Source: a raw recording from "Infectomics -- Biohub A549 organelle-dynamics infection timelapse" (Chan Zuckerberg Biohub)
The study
Live A549 human lung adenocarcinoma cells carrying fluorescent reporters are imaged over time on Mantis, a combined label-free and light-sheet microscope, with or without virus. With this marker pair the record lists dengue virus at MOI 5 (well B2) and an uninfected control (well B1), nine fields each.

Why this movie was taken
It is one field of the dengue well, from a collection made to follow organelles and cell shape during infection; it was not chosen for what it shows. Top panel: fluorescence, green = H2B (nucleus), magenta = CAAX (plasma membrane). Bottom panel: label-free phase of the same field, one plane. No channel reports which cells are infected. 44 frames, 28.1 min apart, from 4 h to 24.13 h after infection (taking the archive's 'hours post perturbation' as the first frame); 0.182 µm per pixel, so the 851-pixel width is about 155 µm. Fluorescence is a projection that may not span the full cell depth, shown with gamma 0.7 and fixed contrast; the brightest parts can saturate. Bleaching, drift and focus are not corrected. Fields of one well may overlap, so they are not independent replicates.

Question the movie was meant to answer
What, if anything, changes in the nuclei, plasma membranes and shape of cells exposed to dengue virus over this period, and does it differ from uninfected cells?

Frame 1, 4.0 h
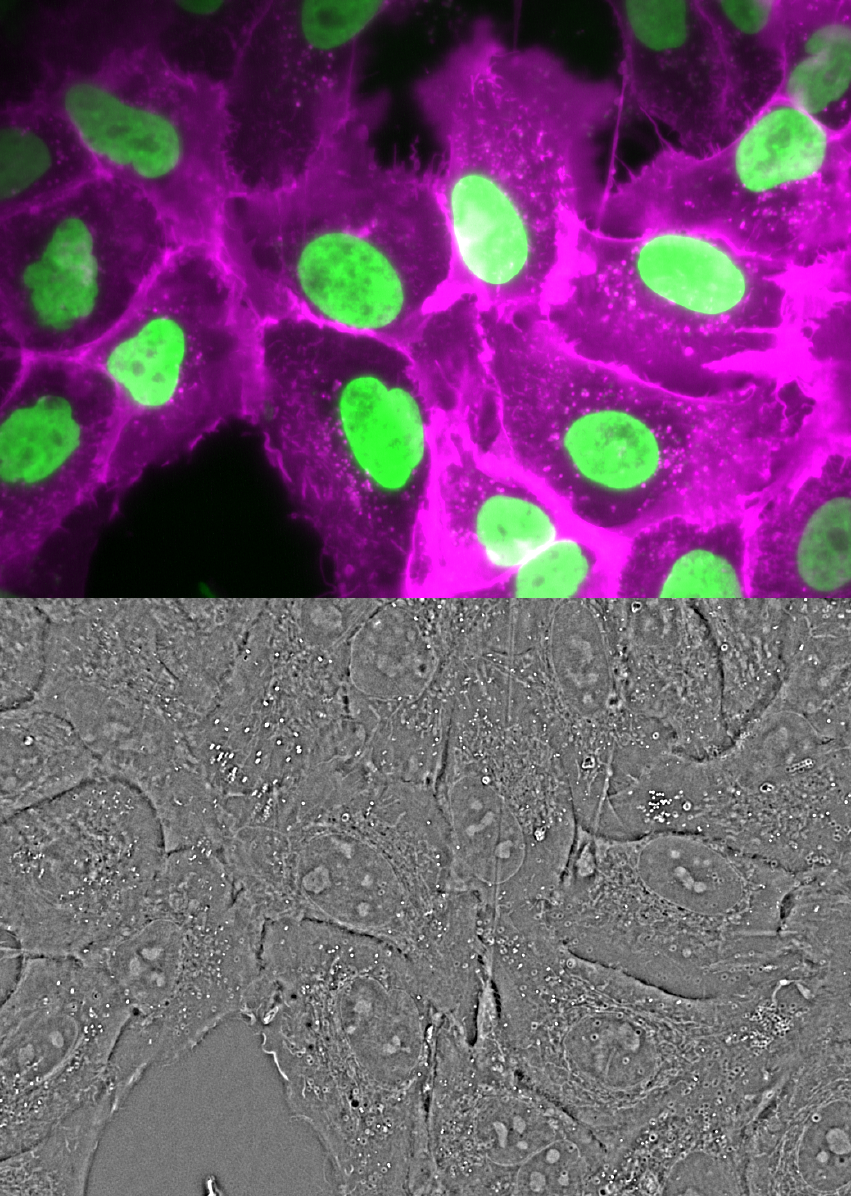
These are A549 lung epithelial cells, a spread, motile and proliferating monolayer exposed to dengue virus. H2B is built into nucleosomes, so it reports chromatin and nuclear shape. The CAAX tag is a lipid anchor that holds its reporter in the plasma membrane and, usually, in some endosomal and Golgi membranes. In other work, dengue enters by endocytosis, fuses in acidified endosomes, and copies its RNA in remodelled ER over roughly the following day. Neither reporter marks the ER or the virus, so the movie can reveal only downstream effects on nuclei, surface and shape, and MOI 5 does not identify which cells are infected.

At 4 h the cells look healthy and adherent. Every clearly visible nucleus is in interphase, with smooth to mildly lobed outlines, and the nucleoli appear as H2B-poor gaps and as distinct bodies in phase. CAAX is strong along contacts and overlapping edges, while puncta around several nuclei are probably endocytic or Golgi-derived vesicles, normal in uninfected cells too. Only the lower-left space, featureless in phase, is cell-free and offers room to migrate. The dark upper area holds nuclei with nucleoli in phase, so its cells carry little or no reporter, and fine protrusions of labelled cells reach over it. Two abutting nuclei may belong to recent daughters, a binucleate cell or crowded neighbours. Reporter levels differ between cells, probably through unequal expression. Nothing here can be assigned to infection, as expected before much viral protein accumulates.

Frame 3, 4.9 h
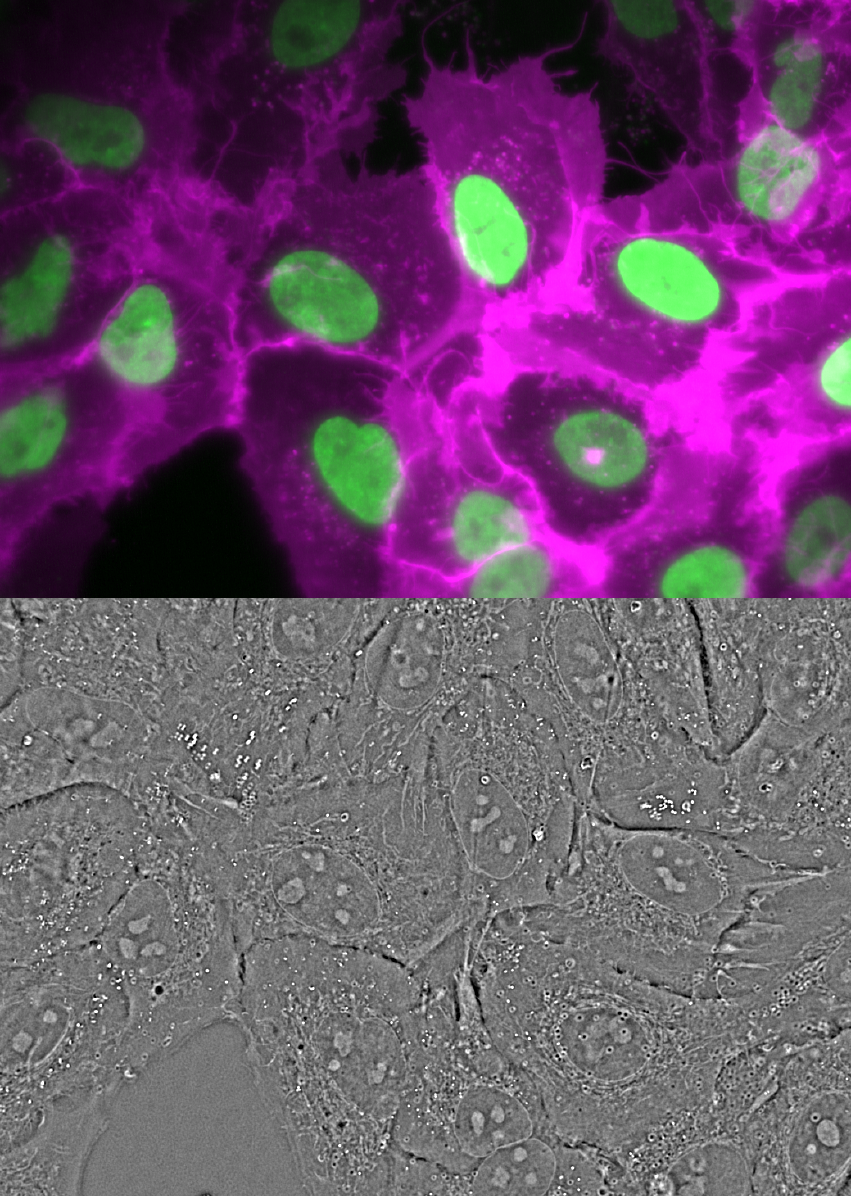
The monolayer is still rearranging by migration, with each cell moving on its own: several nuclei shift by different amounts and in different directions, which a whole-field drift would not produce. A strongly H2B-labelled cell enters from the right, and intense CAAX-rich sheets now surround a neighbouring nucleus. These are probably lamellae from bright cells sliding over or under dimmer ones. The cell facing the poorly labelled upper area has a broad lamella with fine protrusions, probably actin-driven exploration, but its edge is also sharper because the focus changed.

That focus change probably explains much of the fading of CAAX puncta and the smoother chromatin in several nuclei, so neither shows loss of vesicles or altered chromatin; in the two brightest nuclei, saturation hides the texture. A compact CAAX spot over one nucleus is new at 4.9 h. It could be a membrane fold or vesicle above the nucleus, or a nuclear-envelope invagination; the projection cannot separate these. Visible nuclei remain in interphase with clear nucleoli, and nothing here points specifically to dengue.

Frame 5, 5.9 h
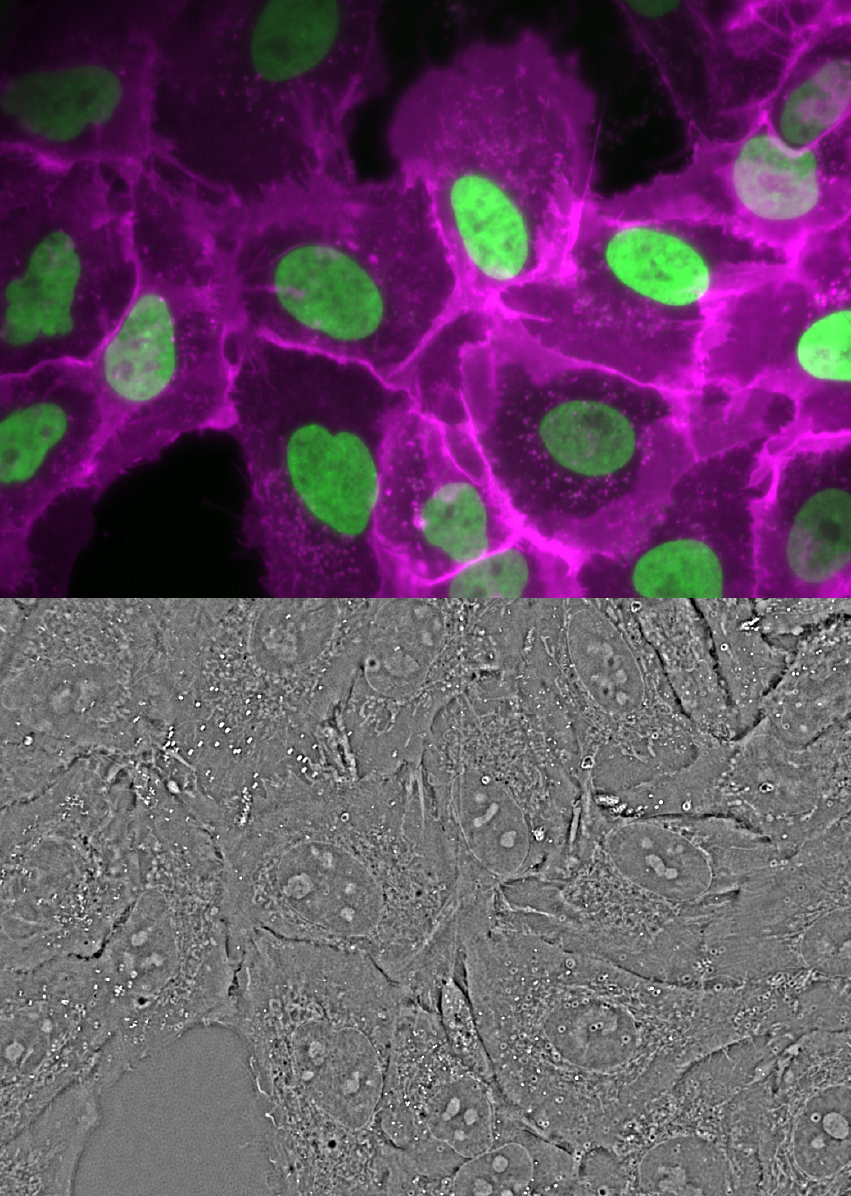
The monolayer keeps remodelling its edges and overlaps, with no division or death visible. The broad CAAX-rich sheets between the central cells first become patchy, then resolve into narrower borders by 5.9 h. This fits lamellae withdrawing from one another, though a shifting focal plane probably contributes. The cell facing the poorly labelled upper area advances its front by several micrometres while its nucleus barely moves, and its spiky margin becomes broad and rounded, suggesting continuing actin-driven spreading ahead of the cell body.

The compact CAAX spot over one nucleus breaks into several small patches at 5.4 h and is almost gone by 5.9 h, when puncta are clearer around that nucleus. A transient fold or dispersing vesicle cluster therefore seems likelier than a stable nuclear-envelope invagination, though focus remains an alternative. Chromatin texture returns in the brightest nuclei as their H2B dims out of saturation, and in the others as focus recovers, so the smoothness was optical in both. Nucleoli persist, and nothing here is specific to dengue.

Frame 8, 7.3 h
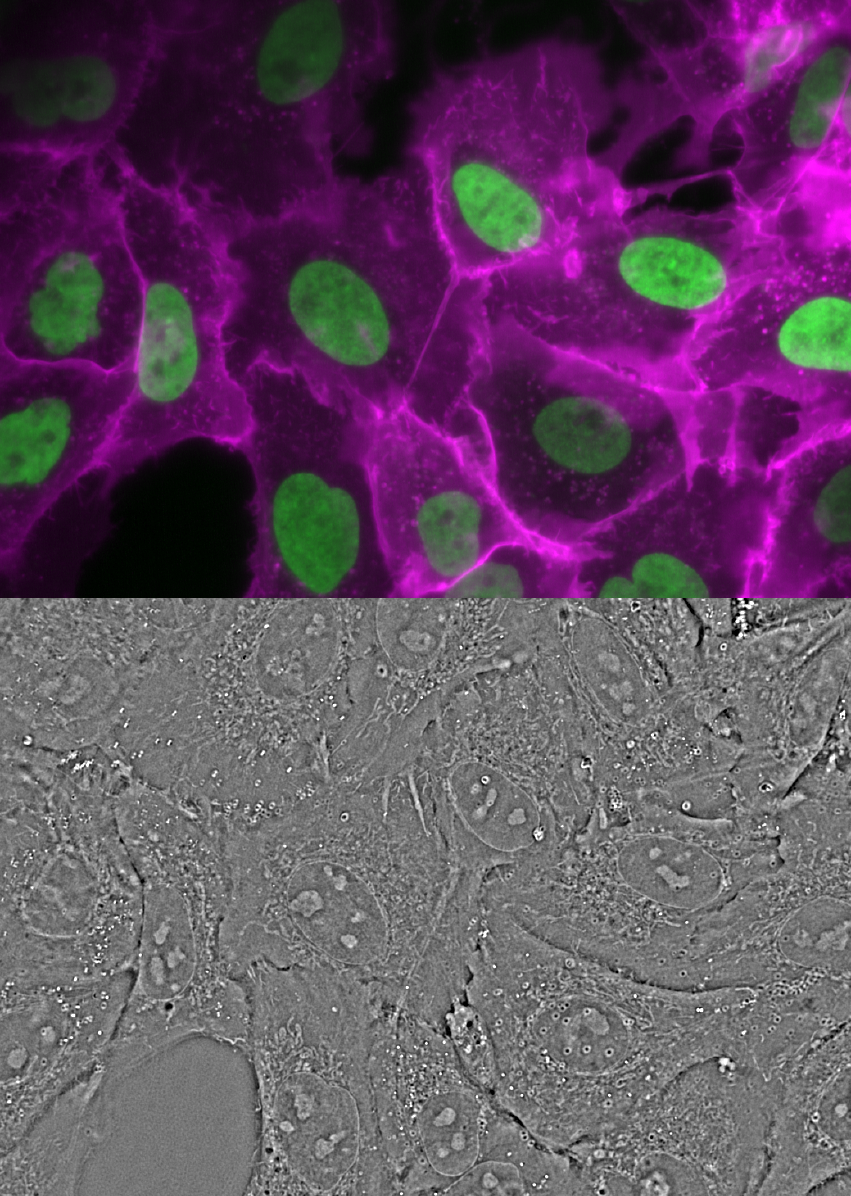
The labelled cells are replacing broad overlaps with new contacts while pulling out of old ones. The cell with the large lamella turns its nucleus, and its thick rear junction thins through several strands at 6.8 h to a single fine tether at 7.3 h, probably a retraction fibre left by actomyosin-driven withdrawal. Its front has stopped advancing. Beside it, CAAX-bearing membrane spreads from the right over or under the poorly labelled cells until only small dark windows remain. The lower-left empty space narrows slightly as its neighbours move in.

Between the central cells, a narrow granular body with a CAAX outline and no visible H2B shortens and thickens from a spindle about 15 µm long. It is probably a cell fragment or the remnant of a dying cell squeezed between its neighbours, although an unlabelled process would look similar.

A left-hand nucleus elongates, probably under crowding or migration forces. H2B dims in several cells, which bleaching could explain. Nucleoli persist, without mitosis, death or anything specific to dengue.

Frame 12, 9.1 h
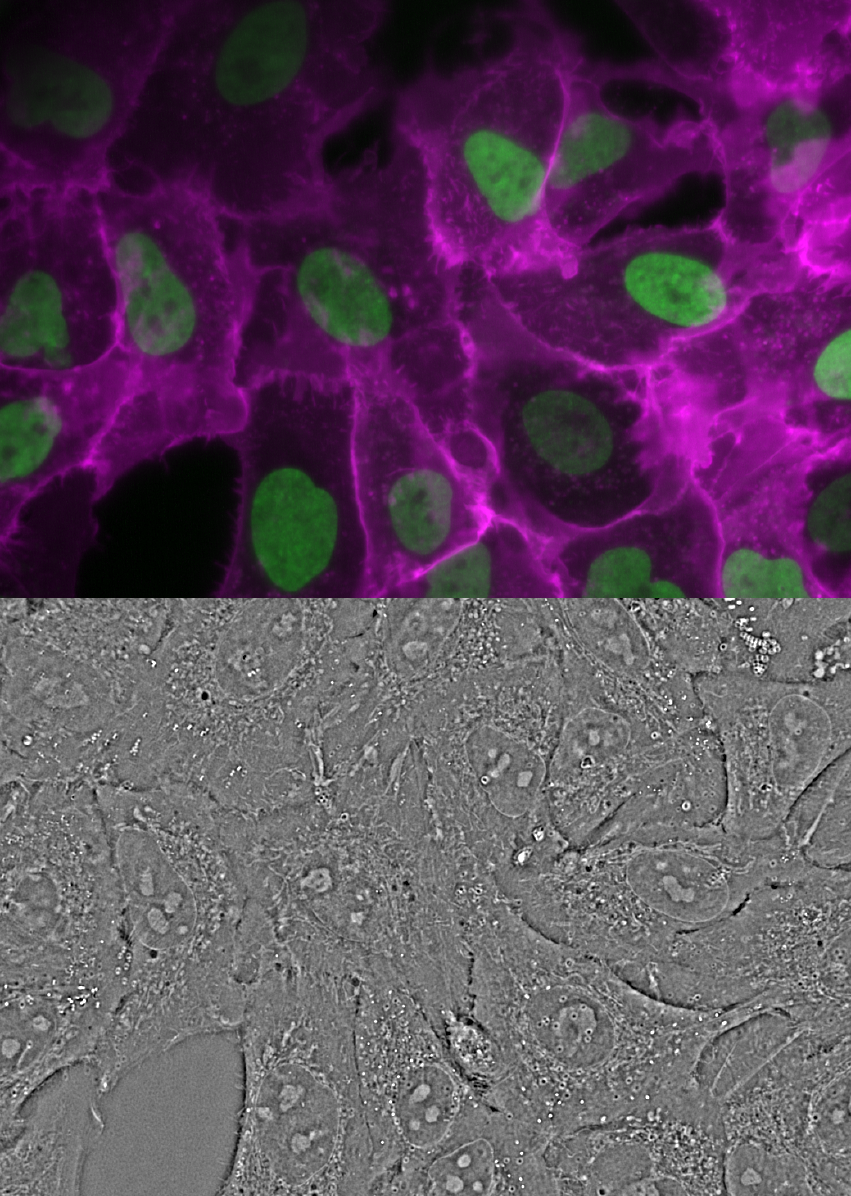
A cell migrates into the upper-right part of the monolayer and wedges in beside the cell with the large lamella. Its H2B-labelled nucleus travels roughly 30 µm between 7.7 and 8.7 h, then nearly stops. Phase shows a thick, rounded body at 8.2 h but a flat nucleus with clear nucleoli by 9.1 h, so it probably crossed its neighbours while thick, then spread and adhered. Its arrival coincides with a sharp new CAAX border, and the large-lamella cell's nucleus tapers beside it, probably squeezed or pulled by shared cytoskeletal forces. I see no mitotic chromatin to suggest that the newcomer was born here.

The large-lamella cell's rear tether is gone by 8.2 h, leaving short fibres along the rear edge, which fits completed detachment. Near its old end, the granular body between the central cells rounds into a refractile cluster about 10 µm across with a CAAX-lined rim, as a dying cell remnant would. Farther right, CAAX-rich sheets gather into a dense, frayed patch beside the dim central nucleus, probably overlapping or ruffling lamellae.

That nucleus keeps its prominent nucleolus while its H2B fades faster than its neighbours' does, so bleaching may be joined by uneven light or depth coverage. These are ordinary epithelial movements; none identifies dengue infection.

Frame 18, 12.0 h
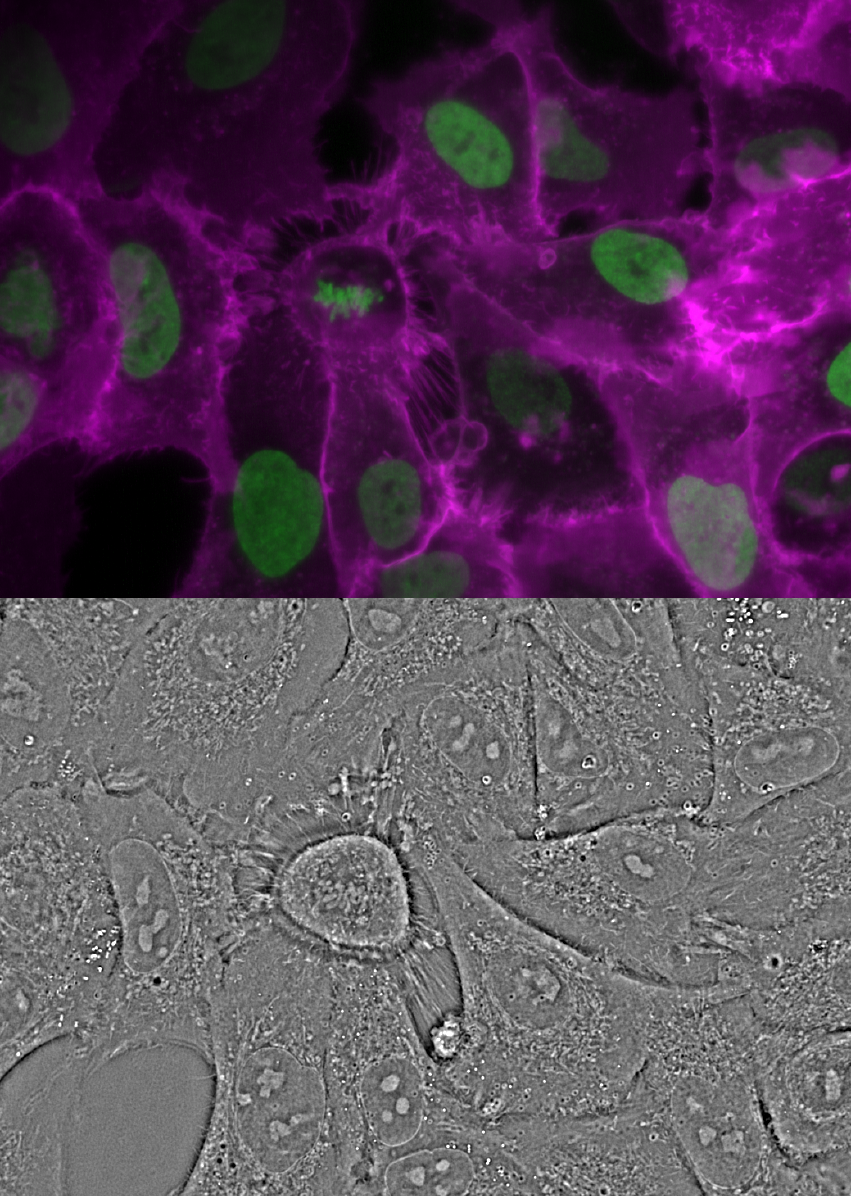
The central cell enters mitosis, the first seen in this movie. Its nucleus is still intact and oval at 11.5 h, but by 12.0 h its H2B-labelled chromosomes form a ragged plate seen edge-on, so nuclear-envelope breakdown and most chromosome congression took less than about 28 min. The plate suggests late prometaphase or early metaphase. The cell also rounds into a thick body without nucleoli, probably through focal-adhesion disassembly, cortical myosin tension and osmotic swelling. CAAX-lined retraction fibres still tie it to its former footprint; in other cells these help orient the spindle and guide respreading.

To its right, the dense CAAX-rich sheet withdraws from beside the dim nucleus and gathers farther up in ridges, while labelled cells spread across much of the nearby dim area. CAAX patches appear beside that dim nucleus from 11.0 h and become more numerous, perhaps endosomal or Golgi membrane, or surface folds.

This cell's infection status is unknown, so its mitosis neither supports nor excludes a dengue effect.

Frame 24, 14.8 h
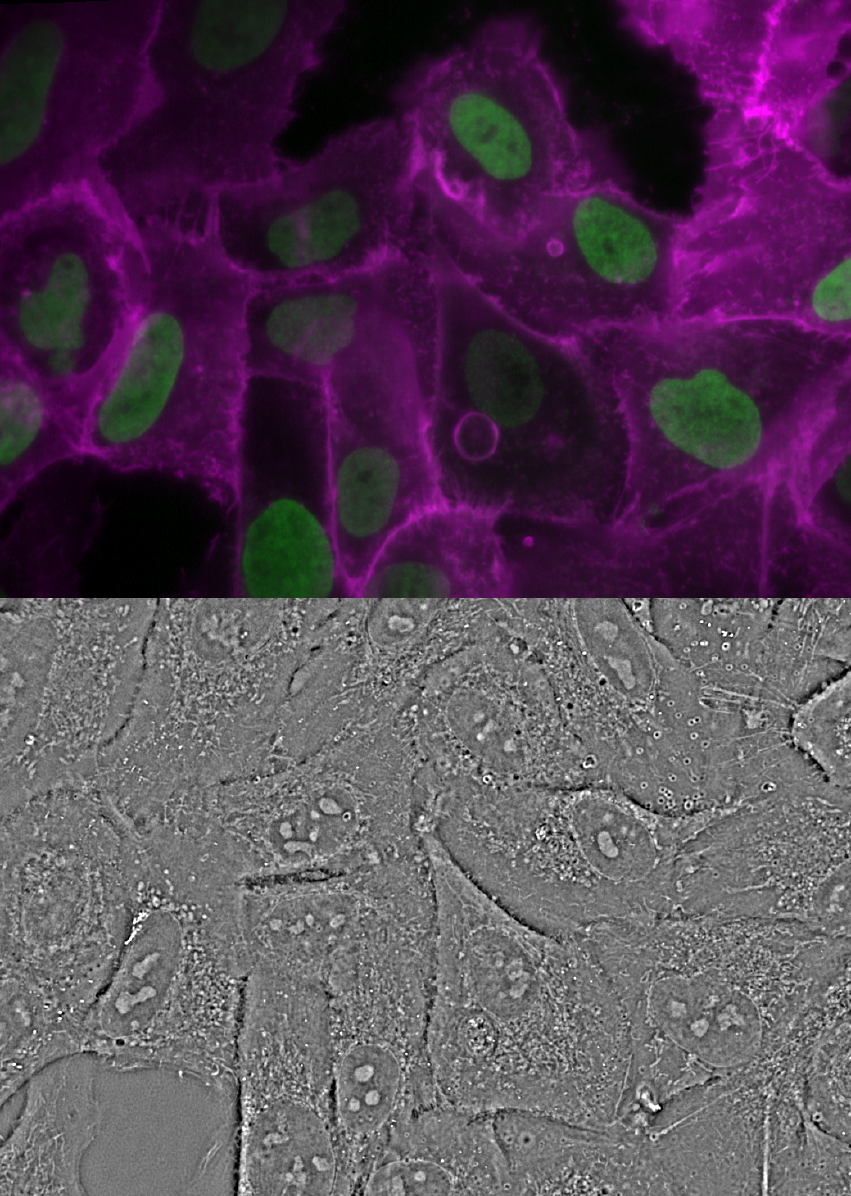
The mitotic cell divides and its daughters return to interphase. Within one 28-min step its chromosome plate becomes two H2B-labelled masses in separating bodies, probably through spindle-driven segregation and actomyosin furrowing. The daughters respread largely along the former footprint by 12.9 h, when small nucleoli emerge, and several per nucleus are distinct by 13.4 h, consistent with resumed rRNA synthesis. The phase-visible cleft between them persists, so abscission cannot be judged.

The newcomer, its own nucleus now drawn out, breaks contact with the large-lamella cell after 13.4 h, thickens and moves off to the right. Its nucleus covers about 25 µm by 14.3 h and reaches the edge of the field by 14.8 h. Its departure uncovers poorly labelled cells, whose nuclei remain visible in phase, rather than bare substrate. Nearby CAAX-rich overlaps resolve into a narrow junction.

Two CAAX rings beside the dim nucleus give way to one of about 8 µm by 12.4 h. In the same step the refractile cluster wedged there loses its bright halo and becomes a granular body inside a smooth outline, within the dim-nucleus cell's footprint. That cell has probably engulfed the remnant, or wrapped it in a membrane pocket, as airway epithelial cells can do with apoptotic cells (PMC7448217). The neighbouring CAAX patches dwindle. None of this identifies infection, but division was clearly completed in this cell.

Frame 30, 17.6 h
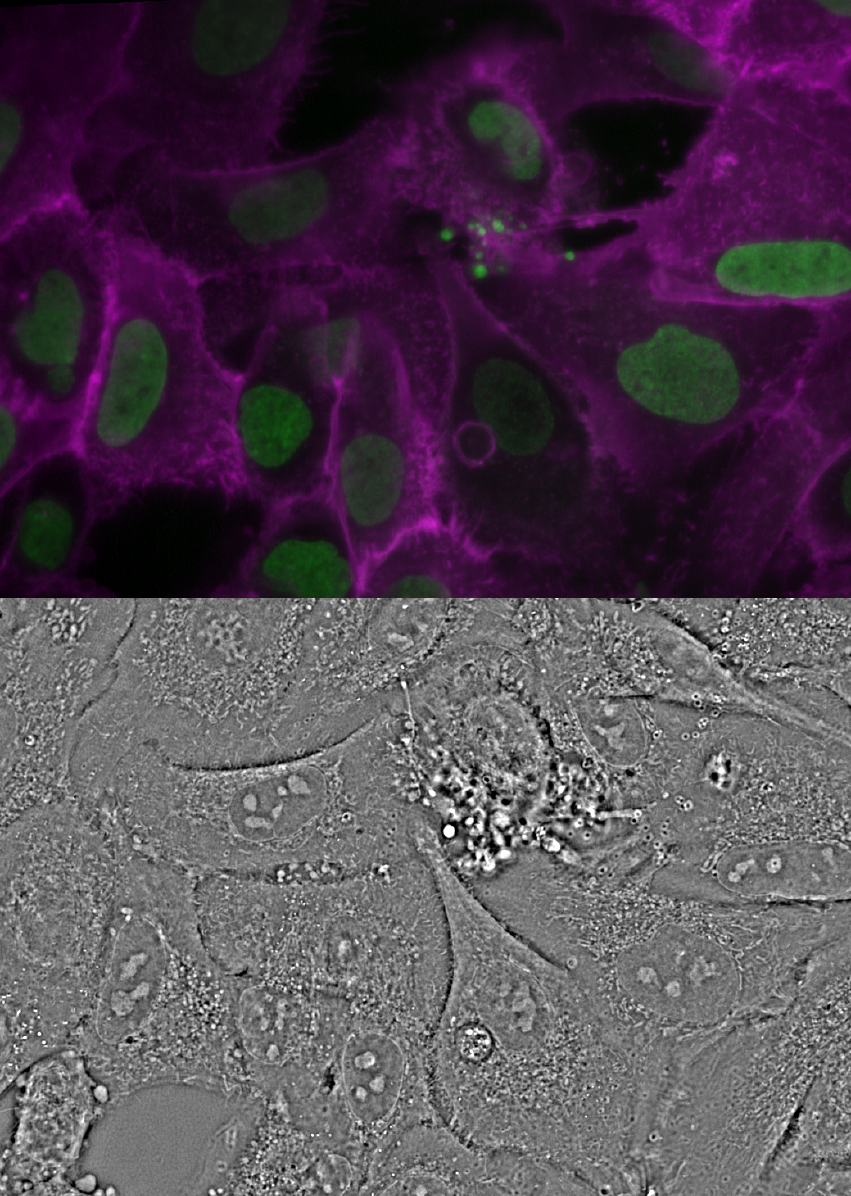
One cell dies while others divide. The cell below the large-lamella cell has a smooth nucleus with nucleoli at 15.7 h. By 16.2 h it has collapsed into a refractile cluster with compact, blurred H2B, and by 16.6 h its chromatin lies in separate bright spheres. Shrinkage followed by nuclear fragmentation strongly suggests apoptosis, probably through caspases driving actomyosin blebbing and DNA cleavage. Many small CAAX rings cluster around the fragments, within the large-lamella cell's outline; they may be engulfment vacuoles or the dead cell's own membrane. The fragments scatter over neighbours by 17.6 h, and the right-hand cell's lamella helps cover the vacated area. In other A549 cultures, dengue-induced death became prominent around 48 h (PMC3817122), so this one is early, and this cell's infection is unknown.

The cell beside the empty space goes from an intact nucleus at 15.7 h to a ragged chromosome plate at 16.2 h and two separated masses at 16.6 h. By 17.6 h its daughters have respread, with decondensing chromatin. A small blebbing cell with compact, irregular chromatin appears at lower left at 17.1 h, pressed against a second rounded body, and its nucleus has expanded by 17.6 h. It is probably a newly divided daughter, since late mitotic cells often bleb. The CAAX ring persists around increasingly refractile contents.

